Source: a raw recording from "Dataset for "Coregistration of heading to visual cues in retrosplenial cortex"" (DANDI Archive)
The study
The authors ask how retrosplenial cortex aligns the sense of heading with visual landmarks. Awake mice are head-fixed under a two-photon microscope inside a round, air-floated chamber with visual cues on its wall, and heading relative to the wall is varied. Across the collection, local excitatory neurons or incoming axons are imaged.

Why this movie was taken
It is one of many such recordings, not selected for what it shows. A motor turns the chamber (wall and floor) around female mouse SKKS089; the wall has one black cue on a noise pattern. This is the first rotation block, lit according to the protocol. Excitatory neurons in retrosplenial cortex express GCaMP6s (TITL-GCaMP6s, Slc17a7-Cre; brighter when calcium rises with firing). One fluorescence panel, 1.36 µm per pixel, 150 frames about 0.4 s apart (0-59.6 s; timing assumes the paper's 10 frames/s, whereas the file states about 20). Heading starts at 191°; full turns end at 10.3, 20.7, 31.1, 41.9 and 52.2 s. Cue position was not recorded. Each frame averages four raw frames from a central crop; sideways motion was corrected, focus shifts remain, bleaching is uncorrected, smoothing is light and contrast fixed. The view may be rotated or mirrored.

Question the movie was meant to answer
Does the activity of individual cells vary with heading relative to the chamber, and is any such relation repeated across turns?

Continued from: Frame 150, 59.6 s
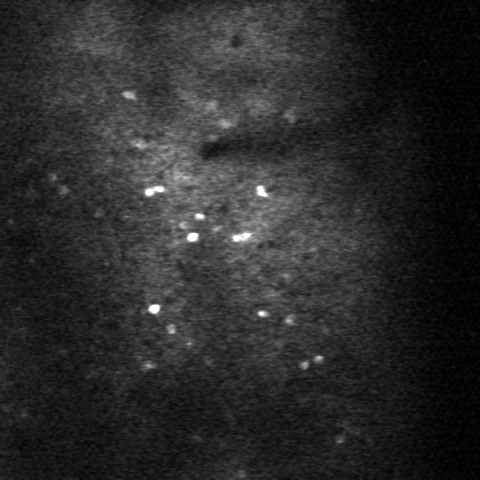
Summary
Excitatory neurons in retrosplenial cortex report spiking through GCaMP6s, which brightens within a frame or two and fades over a second or more. In other work, this area combines visual landmarks with head-direction input, and only a minority of its cells, about 12% in one study of freely moving mice, are tuned to direction [PMC10932540]. Here the chamber turns while the head stays fixed, so the likely drivers are landmarks, floor motion, stepping and internal state.

Activity is sparse and staggered. One upper-left cell dominates at 0.0 s; it later goes through long lulls from about 23 and 38 s and is faint by 59.6 s. The central neuron jumps at 4.0 s and stays bright for over a turn. Brief bursts come near 20–21.6 s. Group onsets follow at roughly 95–135° into turns three to six (about 24, 35, 45 and 55–56 s), with partly changing members. The lower-left neuron stays intense from 48.0 to 59.6 s, longer than a turn. Neuropil changes far less, so global brightness cannot explain this. The neuropil texture shows one clear abrupt depth movement, at 20.0–21.2 s; the other onsets come without one, although slow drift remains possible.

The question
The movie answers it partly. Individual cells clearly vary as the chamber turns, and the population repeats weakly. In turns three to six, 32 of 48 detected onsets fall within 90–150° of the turn, one sixth of the circle, against 5 of 22 in turns one and two; randomly offsetting the turns rarely produces such clustering (about 1–2 in 1,000). The similarity of cells' traces between turns is small but exceeds chance, and is highest when the true turn duration is used. In a second recording of this mouse the same measure did not exceed chance, so the effect should not be generalised.

No single cell shows secure tuning after allowing for the number of cells and few turns. The vessel-edge cell is the best candidate for a repeated onset, at about 100–108° on three successive turns but absent before. Cells do not keep a fixed pattern: at nearly the same heading, 19.6 s (about 323° into turn two) and 51.2 s (about 330° into turn five), the two-lobed body between vessel and central neuron is absent then intense, the lower-left neuron is much brighter the second time, and one lower cell has disappeared. The bursts of 20–21.6 s did not recur at 30.8–32.0 s. Clipping, uncertain cell identity and few turns could hide weak tuning.

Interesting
1. The active set turns over slowly and grows: about 4 bright somata at 0.0 s, 14 at 32.0 s and 17 at 59.6 s, several persisting across turns. Rising engagement or arousal could recruit them. Confidence is low to moderate, because the neuropil texture also changes gradually over the minute, so slow depth drift could bring in new cells. An inert structural label, repeated depth stacks, pupil and running records would separate these.

2. The central neuron and its adjoining partner vary separately: the main body dominates at 32.0 s, the partner at 51.2 s, and both are intense at 59.6 s. Neighbouring neurons may receive different input. Confidence is moderate, since the partner could be a dendrite of the same cell. A depth stack and unclipped trace correlations would test it.

3. Group onsets cluster near one turn phase although their members partly change. A passing landmark or position-locked stepping could provide shared drive to whichever cells are excitable; much of the repetition lies in this shared component, and cell-specific repetition beyond it is not established. Confidence is moderate for the clustering and low for its cause. Recording cue position and stepping, then moving the cue, darkening the chamber or reversing rotation, would tell them apart.

